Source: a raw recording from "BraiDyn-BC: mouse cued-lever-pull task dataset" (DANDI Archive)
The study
Water-restricted, head-fixed mice learn over 15 sessions to pull a lever with the right forelimb within 1 s of a tone and hold it for a water drop, during wide-field imaging of the dorsal cortex.

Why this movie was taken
One of many recordings linking cortical activity to behaviour, not chosen for its content. Female VGluT1-Cre::Ai162 mouse VG1-GC#52, 129 days old, awake, training day 15 of 15. GCaMP6s in excitatory neurons reports population calcium, not single cells, through intact skull. Olfactory bulbs at top, visual cortex at bottom, left hemisphere on the left. Left panel: blue-excited fluorescence, fixed contrast. Right panel: blue dF/F minus violet (calcium-insensitive) dF/F, against each pixel's 25th percentile in the clip, black -5.5% to white +20.3%; some blood-flow signal may remain on vessels. Excerpt 0-59.4 s, 199 frames, each averaging 9 raw frames (about 0.3 s). No spatial scale. Tones (0.2 s) with successful pulls at 3.9 and 24.0 s; water at 4.1 and 24.2 s. Pull bouts start at 4.0, 10.9, 15.1, 18.0, 24.2, 30.8, 34.6, 37.7, 42.4, 48.8, 54.7 and 57.6 s; licks were recorded during each.

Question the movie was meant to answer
How does activity across the dorsal cortex vary over time and place, and does it relate to tones, pulls, licking, water or body movement?

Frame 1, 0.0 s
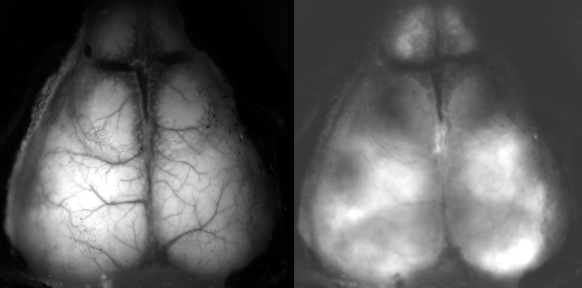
The dorsal cortex of an awake, trained mouse is already active about 4 s before the first tone, so this state cannot be a response to any tone, water drop or pull listed here, although it could follow events before the excerpt began, which are not given. Excitatory (VGluT1) neurons carry GCaMP6s, which brightens when spiking and synaptic input let calcium into the cells. Each patch therefore sums many somata, dendrites and axons, blurred through bone and smoothed by the sensor's slow decay of up to a second or so.

Frontal motor areas plan and drive the forelimb and tongue, the somatosensory cortex behind them receives touch and limb feedback, and visual and retrosplenial areas lie farther back. Thalamic loops, callosal axons and arousal link them, and the recording asks how these areas behave around tones, pulls, licks and reward.

Corrected dF/F is high in both hemispheres over probable limb and trunk somatosensory cortex, in a band farther back and lateral, in the right posterior visual region and in the olfactory bulbs. Lateral frontal cortex is near its baseline and medial retrosplenial cortex is intermediate. This pattern could reflect spontaneous movement, whisking or sniffing, or a fluctuation in arousal; one frame cannot separate them. The sharp bright strip on the midline follows the sagittal sinus and is probably residual blood signal.

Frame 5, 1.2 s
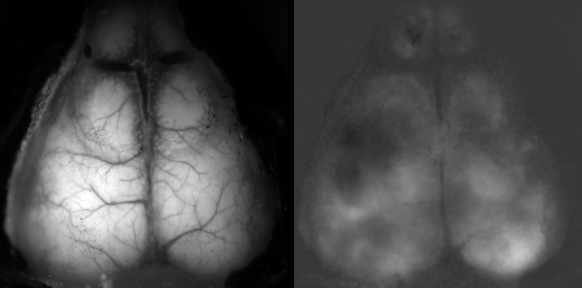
The excitatory population is coming out of the active state it began in, and the fall is too widespread to be the end of one local sensory response. Limb and trunk somatosensory cortex dims on both sides together, little in the first 0.3 s and then steeply, as the olfactory bulbs also fade. Firing has probably dropped sharply, while GCaMP6s, slow to release calcium, stretches the visible decline. Shared thalamic drive, callosal coupling or waning arousal could synchronise the hemispheres.

The decline is not uniform. Right posterior visual cortex stays highest, at about 11%, whereas left lateral sensorimotor cortex sinks to near its baseline. Anterior frontal cortex, low from the start, dips slightly and returns to about 2-3%, so the main change is a loss of strong somatosensory and posterior activity, not a transfer forward. No tone or listed pull falls here, but the load sensor averages 1.2 times its session mean over the first 2 s, so body movement may accompany this activity.

The midline strip vanished within 0.3 s without a matching sideways shift of the brain. A fast change of blood in the sinus, or a movement in depth, could produce it, and neither needs a neural source.

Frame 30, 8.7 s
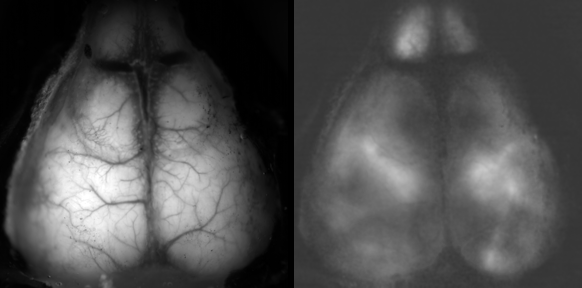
The excitatory population goes from a quiet cortex to a broad surge around the first rewarded pull, then settles into a sustained somatosensory state while the mouse keeps working the lever and licking. After a brief partial rise at 2.4 s, most areas are near baseline at 3.6 s, just before the tone, with right visual cortex still raised. By 4.8 s, after tone, pull, water and licking, dF/F is up across frontal, somatosensory and posterior cortex in both hemispheres, while medial frontal cortex lags. Events this close together cannot be separated here.

By 6.3 s activity has concentrated in probable limb and trunk cortex on both sides. It persists there at 7.5 s while posterior cortex drops to near baseline, so sensor decay alone cannot explain it. Ongoing input is likelier, because the lever bout is still under way and licks are recorded until 6.7 s and again from 7.6 s. A right-forelimb pull alone would favour the left hemisphere, so bilateral limb or postural movement, with licking, fits better.

The olfactory bulbs, still low at 4.8 s, become strong by 6.3 s and stay so, possibly through sniffing. By 8.7 s posterior cortex is rising again on both sides, with a small bright patch in right visual cortex, during this continuing bout and with no new tone or reward.

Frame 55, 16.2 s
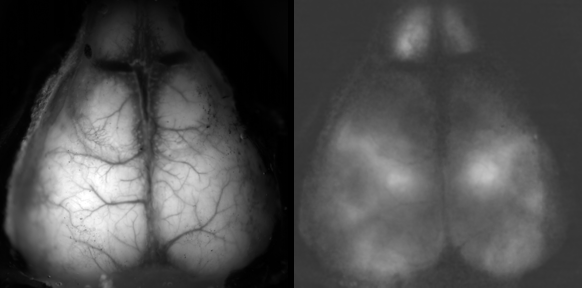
The excitatory population cycles through a broad active state, a near-silent lull and a renewed somatosensory state, around two pulls made without tone or water. By 9.9 s activity has spread through lateral frontal, somatosensory and posterior cortex on both sides, just after the long rewarded lever bout ends at 9.7 s. Release of the lever and the body movement still recorded then are simpler explanations than preparation for the 10.9 s pull. A left posterolateral patch peaks at 10.5 s, before that pull, and the bulbs are at their strongest so far.

Frontal cortex is near baseline by 12.6 s, while limb cortex and the bulbs fade more slowly. By 13.8 s little remains beyond weak posterior visual patches and the left bulb, and the load sensor falls to 0.3 of its session mean, so the mouse is nearly still. In this lull, paired posteromedial patches, retrosplenial or medial visual, flare to about 6% at 14.1-14.4 s with no listed event, showing that the quiet cortex is not uniformly silent.

Sensorimotor cortex is still quiet at 14.7 s, so the 15.1 s pull needs no broad build-up beforehand. By 16.2 s limb and trunk cortex and the bulbs are active again, so this pattern does not require tone or reward. The right patch is at least as strong as the left, again suggesting bilateral body movement, perhaps with licking and sniffing, beyond the right forelimb.

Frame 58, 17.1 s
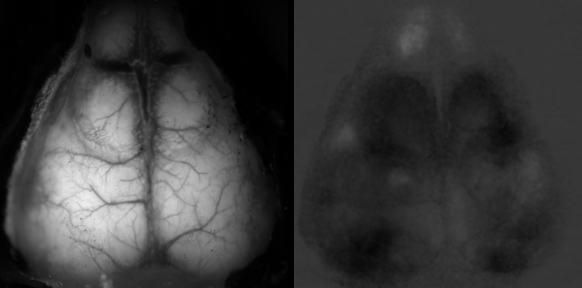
The excitatory population has dropped from the post-pull somatosensory state into another lull within about 0.9 s, before the 18.0 s pull. Frontal cortex dims first, then posterior visual cortex, while limb and trunk cortex holds out longest, still standing above its surroundings at 16.8 s on both sides. This order suggests that body-related input outlasts the wider activation, as after the 10.9 s pull, though a higher starting level also delays the fade.

By 17.1 s both limb patches have fallen to their reference level. The left stands about 2% above its dimmer surroundings and the right less than 1%, a difference too small to say that the hemispheres lost their input at different times. Weak lateral patches, possibly face or whisker cortex, and the left olfactory bulb also persist.

Frontal and posterior visual cortex now lie below their 25th-percentile reference. Firing is probably low there, perhaps through withdrawn excitation or local inhibition, but blood flowing in after the surge also darkens this frame and may not be fully corrected.

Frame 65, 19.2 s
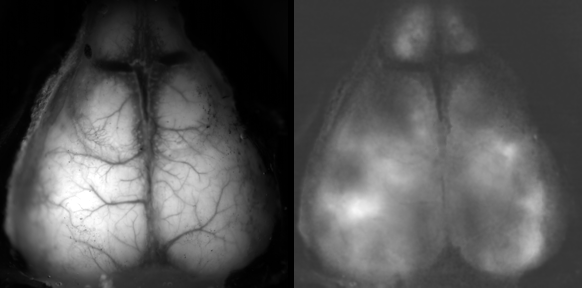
The excitatory population passes from its deepest lull into a broad surge around the 18.0 s pull, without tone or reward. Posterior visual cortex first sinks further on both sides, lowest near 17.7 s, then climbs above baseline by 18.6 s. So fast a rebound points to withdrawn and then restored excitation more than to slow blood flow, which may still have deepened the dip.

Small paired patches in frontal cortex appear at 17.4 s and fade by pull onset. They could be brief motor preparation, though an unrelated burst fits too. By 18.6 s limb cortex and lateral frontal cortex are active on both sides while medial frontal cortex lags, consistent with bilateral movement and limb feedback.

By 19.2 s the olfactory bulbs and medial frontal cortex have joined, and a left posterolateral patch, perhaps whisker or higher visual cortex, flares within 0.3 s while a patch just ahead of it stays low. The right posterolateral rim had brightened earlier, so these areas are recruited at different times in the two hemispheres.

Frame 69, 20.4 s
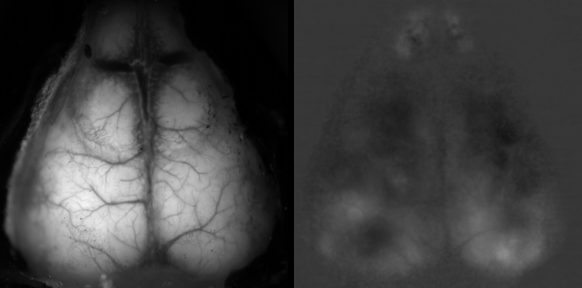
The excitatory population reaches the top of the surge and then shuts down within about 0.9 s, beginning just after the mouse releases the lever at 19.2 s. The left posterolateral patch, the right posterolateral rim and the olfactory bulbs are strongest near 19.5 s. Lateral frontal cortex is already fading by 19.8 s and is below reference on both sides by 20.1 s. A strip of medial frontal cortex, recruited late, still stands above it then. Limb cortex and the bulbs follow by 20.4 s. Such a steep fall, given GCaMP6s's slow decay, suggests that firing largely stopped. Body load drops from 2.2 times its session mean at 18-20 s to 0.4 over the next 2 s, so the end of movement and its feedback is a likely cause.

Posterior cortex does not switch off as a unit. Right visual cortex holds its signal while its lateral rim fades, whereas part of left visual cortex drops below reference. Sensor decay alone would not sustain one side, so the right probably still receives input; local inhibition or residual blood signal could deepen the left dip.

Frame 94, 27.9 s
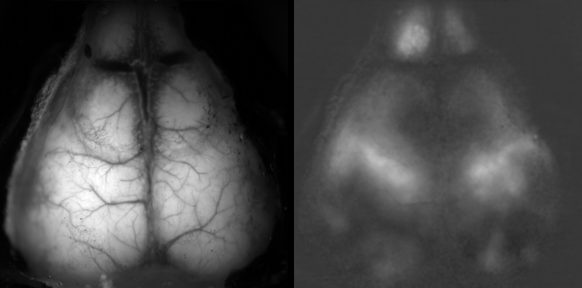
The excitatory population reorganises before the second rewarded pull, then runs in order from medial to frontal and face to limb areas and settles into the same sustained somatosensory state as before. Visual cortex revives on both sides by 21.6 s, stronger on the right, and subsides by 22.5 s. Body load is 0.4-0.5 of its session mean from 20 to 24 s, so the mouse is nearly still. At 23.7 s, before the tone, left visual cortex flares from near zero to about 10% within 0.3 s, with a smaller flare along the right lateral rim. It cannot be a tone response; visual input or arousal could drive it.

By the tone at 24.0 s, limb cortex and the olfactory bulbs are far below reference while retrosplenial cortex stands above it. Withdrawn body feedback fits, but over limb cortex blue fluorescence is only 2-3% low while the blood-sensitive violet signal, estimated from the two panels, is about 3% high, so subtraction deepens the dip.

Retrosplenial cortex leads at 24.3 s, frontal and probable face cortex follow at 24.6-24.9 s as licking begins, and limb cortex overtakes them from 25.5 s, peaking near 26.1 s. Motor drive followed by limb feedback would give this order, though tone, pull, water and licks nearly coincide. Limb cortex persists at 27.9 s as posterior cortex fades, with the lever bout still under way, while medial frontal cortex stays low.

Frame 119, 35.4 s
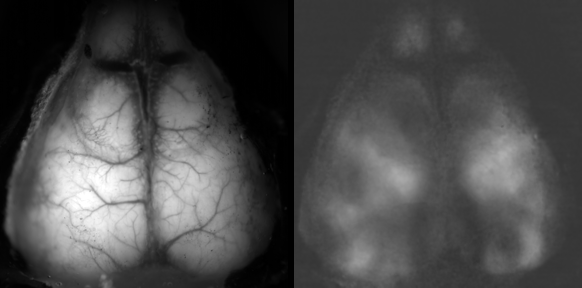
The excitatory population ends its long post-reward state, then alternates between body-related and posterior activity around two unrewarded pulls. Limb cortex stays high through 29.1 s, about 5 s after water, and is weak but not silent at 30.3 s, while medial and posterior cortex sit below reference. It fades within about 1.2 s of lever release and the last licks at 28.7-28.8 s, so continuing movement probably sustained it. After the 30.8 s pull, limb and lateral frontal cortex and the bulbs are active again by 31.8 s.

By 32.7-33.0 s activity has moved to retrosplenial cortex on both sides and to right visual and neighbouring lateral cortex, leaving only thin limb strips. The paired retrosplenial patches flank a darker sinus, so neural activity fits better than a vessel artefact. Body load is a little below average here, so a pause between movements is possible, but limb cortex is still 3% above reference, unlike before the second tone.

Limb cortex recovers to a peak at 33.9 s and then sags by 34.5 s, immediately before the 34.6 s pull. Unlisted movement fits that better than preparation, which should build up to the pull. By 35.4 s it is strong, especially on the right, yet the bulbs have weakened, so the two are only loosely coupled. A rim around dimmer right visual cortex may be higher visual areas.

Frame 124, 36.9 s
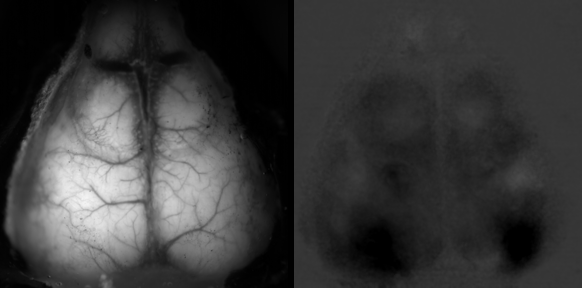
The excitatory population shuts down within about 1.5 s, falling from the post-pull somatosensory state into a deep lull before the 37.7 s pull. Left limb cortex fades first and is weak by 36.0 s, whereas right limb cortex and its lateral neighbour outlast it, as one-sided body or face input would allow. The olfactory bulbs, already weak, hold at 2-3% until 36.0 s and then fall to reference, so they neither lead the shutdown nor long outlast it. Body load falls to 0.2 of its session mean after 36 s, so the mouse is nearly still.

Right visual cortex splits: a small posteromedial patch survives to 36.6 s while the lateral rim, strong at 35.7 s, drops far below reference. By 36.9 s visual cortex is darkest on both sides. Withdrawn excitation or local inhibition probably contributes, though blood inflow after the surge could exaggerate so deep a dip.

Faint paired frontal patches stand above their surroundings from 36.6 s, as they did before the 18.0 s pull. This recurrence modestly favours preparation, but the patches remain near or below reference.

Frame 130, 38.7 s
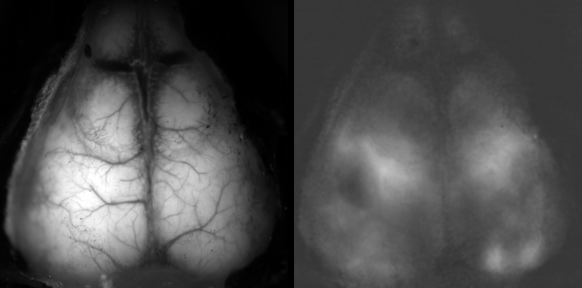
The excitatory population leaves its lull in an ordered wave around the unrewarded 37.7 s pull, spreading from medial to frontal to limb cortex. Limb cortex first sinks on both sides, so the lull deepens through 37.2 s. By 37.5 s retrosplenial cortex and the medial strip ahead of it stand out between the still-dark limb areas. They rise as body input is lowest, as before the second tone, though here the frame may overlap pull onset.

Frontal cortex follows on both sides at 37.8 s, while limb cortex stays low. By 38.4 s limb cortex is strong, and frontal cortex is fading by 38.7 s. Motor drive followed by limb feedback would produce this order; slow sensor rise blurs the exact delays. The left limb patch becomes brightest, as right-forelimb feedback would predict, but the strong right patch still implies bilateral movement.

A left lateral patch, probably whisker cortex, stays low, and visual cortex rebounds within about 1 s, weakening blood flow as the main cause of its dip.

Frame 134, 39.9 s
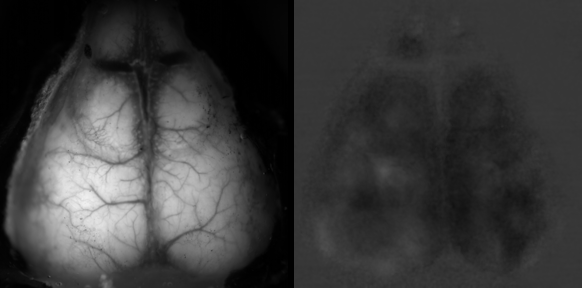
The excitatory population shuts down about 2 s after the 37.7 s pull, slowly at first and then almost everywhere between 39.3 and 39.9 s. Lateral frontal cortex goes first, below reference on the left by 39.3 s and on both sides by 39.6 s, while medial frontal cortex holds out slightly longer. Motor drive probably ends before limb feedback does, since limb cortex shrinks to compact cores that still stand out at 39.6 s.

By 39.9 s only a small left limb core remains. Right-forelimb feedback could favour that side, but after the 34.6 s pull the right outlasted the left, so the pull alone does not set the order.

Right visual cortex peaks near 39.0 s as limb cortex fades, so it has its own input. The olfactory bulbs were hardly recruited by this pull: they stay near 1% from 39.0 to 39.6 s and then fall below reference with the cortex, so sniffing-related drive was probably weak. The final dip is so widespread that lost arousal or residual blood signal probably adds to it.

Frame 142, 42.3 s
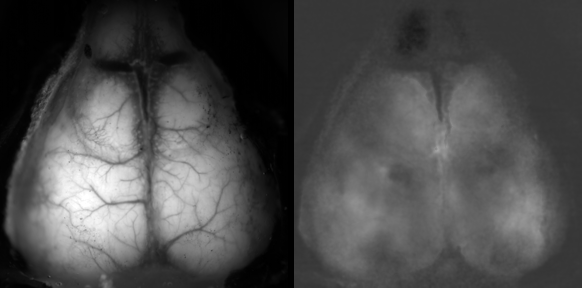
The excitatory population sinks into a lull confined mostly to body-related cortex, then wakes from posterior and frontal areas before the unrewarded 42.4 s pull. Limb cortex keeps falling on both sides and, by 40.8 s, forms sharply bounded dips, compact on the left and broader on the right. Withdrawn body feedback fits, because load averages only 0.1 of its session mean from 40 to 42 s: the animal is almost still. Part of the later depth is not neural, since by 41.7 s blue fluorescence over limb cortex has recovered to 2-3% below reference while the blood-sensitive violet signal, estimated from the two panels, has risen 3-4%.

Posterior cortex recovers first. The anterolateral edge of right visual cortex, possibly a higher visual area, rises from 40.8 s and its left counterpart follows by 41.1 s; both flare at 41.7 s while limb cortex stays dark. By 42.0 s, before the listed pull, frontal cortex is active on both sides. This strengthens the case for motor preparation, but a left lateral patch, perhaps whisker cortex, is active too, so face movement or arousal remains possible. The bulbs are then at their lowest, so rising arousal or whisking need not engage them.

By 42.3 s, in a frame that may overlap pull onset, limb cortex has jumped upward but still trails its surroundings, as feedback following motor drive would.

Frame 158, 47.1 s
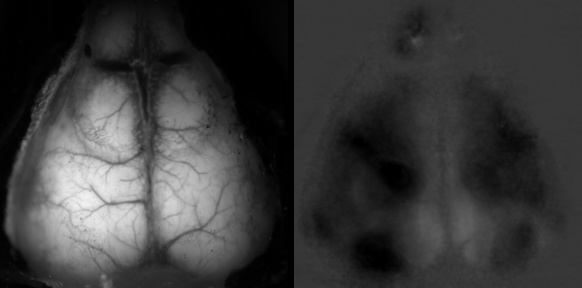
The excitatory population runs through a full cycle after the 42.4 s pull, from broad surge to limb-centred activity to a lull with retrosplenial cortex slightly raised. By 43.2 s limb cortex has overtaken the frontal areas that were active before it, and the olfactory bulbs have joined. This fits limb feedback following motor drive. A left posterolateral patch, perhaps whisker or higher visual cortex, is as strong as limb cortex and peaks near 20% at 43.5 s, so the surge is not only a limb response. At 44.7 s the limb patches persist while medial posterior cortex is near reference, just after lever release at 44.5 s.

Left limb cortex has largely faded by 45.6 s while the right patch and two left lateral patches remain, so these areas lose input separately. The bulbs weaken and then recover, again only loosely tied to limb cortex. At 46.2-46.5 s, without a listed event, right visual cortex flares to about 16%, with a weaker left posterolateral counterpart; visual input or arousal could drive it.

By 47.1 s the left limb band has become a dip of similar shape. Blue fluorescence there is only about 2% below reference, while the blood-sensitive violet signal, estimated from the two panels, is about 3% above its median. Blood leaving recently active tissue therefore probably contributes as much as lost excitation. Retrosplenial cortex rises to about 3% on both sides.

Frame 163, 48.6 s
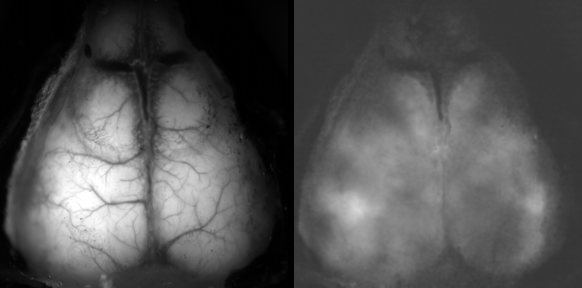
The excitatory population deepens its lull and then wakes almost everywhere at once around the unrewarded 48.8 s pull. Visual cortex falls far below reference on both sides by 47.4 s, in blue fluorescence itself and with little change in the blood-sensitive violet signal estimated from the two panels, so excitation has probably been withdrawn there. The compact left limb dip differs: blue is only about 1% low while violet is up by nearly 5%, so it mostly reflects falling blood volume and its subtraction. Retrosplenial cortex stays 1-3% above reference, so this pause spares the medial network. Body load is 0.2 of its session mean from 46 to 48 s.

Frontal cortex recovers to near reference by 48.0 s, and paired lateral sensorimotor patches rise by 48.3 s, before the listed pull, while limb and visual cortex are still low. This again allows motor preparation, perhaps of forelimb or face, though unlisted movement fits too.

By 48.6 s, in a frame that may overlap pull onset, both hemispheres have jumped within 0.3 s. The left posterolateral patch and right lateral rim lead, rather than limb cortex, which suggests whisking or arousal joining the movement. The olfactory bulbs rise only weakly. The bright sinus edges come without a sideways shift of the brain, so fast blood or depth changes are likelier there than sliding tissue, and neither explains the broad cortical patches.

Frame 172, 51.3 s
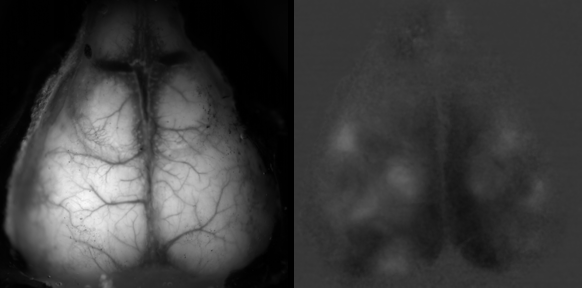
The excitatory population completes the surge around the unrewarded 48.8 s pull, then shuts down mostly between 50.4 and 51.3 s, after the lever is released at 50.0 s. Limb and neighbouring lateral cortex overtake the posterolateral leaders by 49.2 s on the right and by 49.5 s on the left, and the olfactory bulbs strengthen later, so they follow the cortex here. Frontal cortex fades by 50.4 s while limb cortex stays strong, again consistent with feedback outlasting motor drive.

Within the left limb band, the peak moves backward and toward the midline between 49.5 and 50.4 s. In mouse somatosensory maps, hindlimb and trunk lie in that direction from forelimb, so postural adjustment may follow the pull. A low lateral zone, probably whisker cortex, is bordered by active tissue, arguing against uniform arousal alone.

By 51.3 s the limb cores are weak, but paired anterolateral patches, perhaps mouth or face cortex, remain and the left has brightened slightly. Retrosplenial cortex now lies below reference, especially on the right, so not every pause spares the medial network; residual blood signal may deepen this dip.

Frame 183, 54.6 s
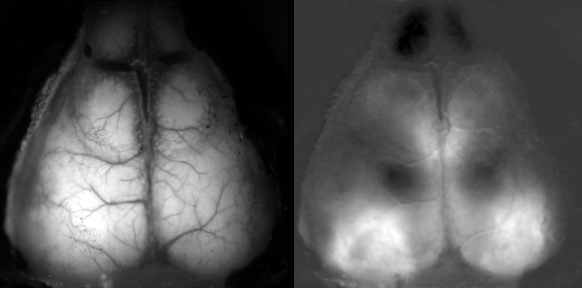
The excitatory population sinks into a deep, limb-centred lull and then wakes from visual and medial cortex just before the unrewarded 54.7 s pull. Limb cortex loses its last cores by 51.9 s and falls far below reference on both sides by 54.0 s. Body load is 0.3 of its session mean from 52 to 54 s, so body feedback is low. Yet blue fluorescence over limb cortex is only 1-2% below reference then, and at 54.3 s slightly above it, while the blood-sensitive violet signal, estimated from the two panels, has risen 4-6%. Falling blood volume therefore makes much of this dip.

The lull is punctuated by local bursts. Right visual cortex flares at 52.8 s; a left lateral patch (perhaps whisker cortex) and paired frontal patches peak at 53.1 s, and retrosplenial cortex stands out by 53.4 s. All are weak or gone by 54.0 s, so the frontal patches faded well before this pull, weakening the idea that they mark preparation.

Visual cortex starts to surge at 54.3 s, rising from about -4 to +8% on the left before the pull, with weaker right visual and retrosplenial rises. By 54.6 s, in a frame that may overlap pull onset, it and the medial strip ahead of limb cortex have surged on both sides. Limb cortex, though rising, trails, as feedback would. Arousal or visual input could lead here, yet the bulbs stay dark, so sniffing-related drive has apparently not joined.

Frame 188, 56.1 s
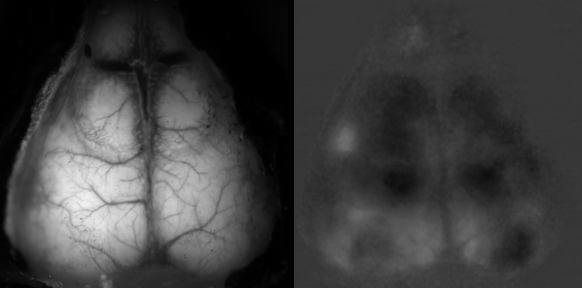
The excitatory population turns the visual-led surge around the 54.7 s pull into a brief general activation, then shuts down within about 0.9 s. Limb cortex climbs out of its dip on both sides by 54.9 s but never overtakes its surroundings, and by 56.1 s it is far below reference again, this time with blue fluorescence itself about 5% low, so lost excitation is a better explanation than blood. The limb-dominated phase that I expected to follow did not come, so a pull with licking need not be followed by strong limb activity. The lever bout lasts only 0.2 s and load stays at 0.6 of its session mean, so this bout involved little body movement, while arousal or visual input probably drove the posterior peak at 55.2 s.

The olfactory bulbs turn positive only by 55.2 s, after the cortex. A compact left anterolateral patch, probably mouth or face cortex, emerges then and still stands out at 56.1 s, so it probably receives its own input. Lick contact is recorded only at 54.7 s, so mouth movement that did not reach the sensor may have sustained it.

Visual cortex fades unevenly: by 56.1 s part of the right side is a dip while its medial flank stays above reference. Local loss of excitation or inhibition fits, though residual blood signal could contribute.

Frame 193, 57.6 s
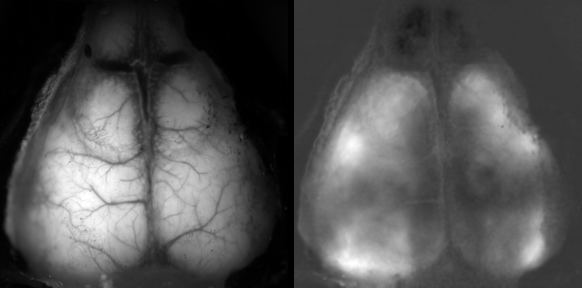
The excitatory population sinks into one of the deepest lulls of the clip, then wakes from visual cortex just before the unrewarded 57.6 s pull. Limb cortex darkens first, and by 57.0 s frontal cortex and nearly all of the right hemisphere have joined it far below reference. Blue fluorescence itself falls by 4-9% in limb and right visual cortex, and body load is 0.3 of its session mean, so excitation is probably withdrawn widely while the mouse is still, although blood accounts for part of the fall on the right.

By 57.3 s visual cortex has surged on both sides, broadly on the left but mainly along the lateral rim on the right, while limb cortex stays low. Retrosplenial cortex does not lead this time, so visual cortex can wake without a strong medial signal. Visual input or arousal could drive it; so fast a rebound is hard to explain by blood flow.

Lateral frontal cortex and the left mouth or face patch follow strongly by 57.6 s, as motor drive and orofacial movement would predict. Limb cortex rises but trails, consistent with later feedback, and the olfactory bulbs remain below reference, again uncoupled from cortical onset.

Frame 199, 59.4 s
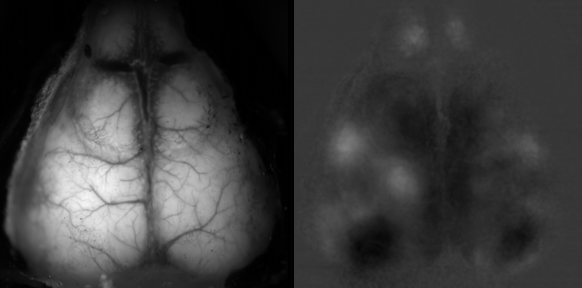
The excitatory population carries the surge around the 57.6 s pull from motor and face areas to nearly the whole cortex, then shuts down mostly between 58.8 and 59.4 s. The left mouth or face patch peaks near 57.9 s, with an active band reaching toward limb cortex, while visual cortex already fades. Medial frontal and retrosplenial cortex join by 58.5 s, as does a left posterolateral patch, perhaps whisker cortex. So late and even a spread suggests arousal added to movement.

In the shutdown, the face patch and a left limb or trunk core outlast their weaker right counterparts, probably through continuing orofacial and body input. Visual cortex becomes a paired dip; blue fluorescence falls there by 4-6%, more than the estimated blood-sensitive violet signal, so lost excitation is the likelier main cause. The olfactory bulbs, positive from 58.2 s, stay above reference, so they need not collapse with the cortex.

Across the clip, similar surges accompany rewarded and unrewarded pulls, and cortical activity follows the load sensor closely (r about 0.8 for forelimb cortex in 2 s means). Limb cortex falls below 5% only 0.9-1.6 s after each lever release except the first, where activity runs into the next pull. Its long duration after reward therefore matches the long lever and lick bouts. Movement, licking and arousal fit better than tone or water as main drivers, though two rewarded trials cannot exclude smaller contributions.

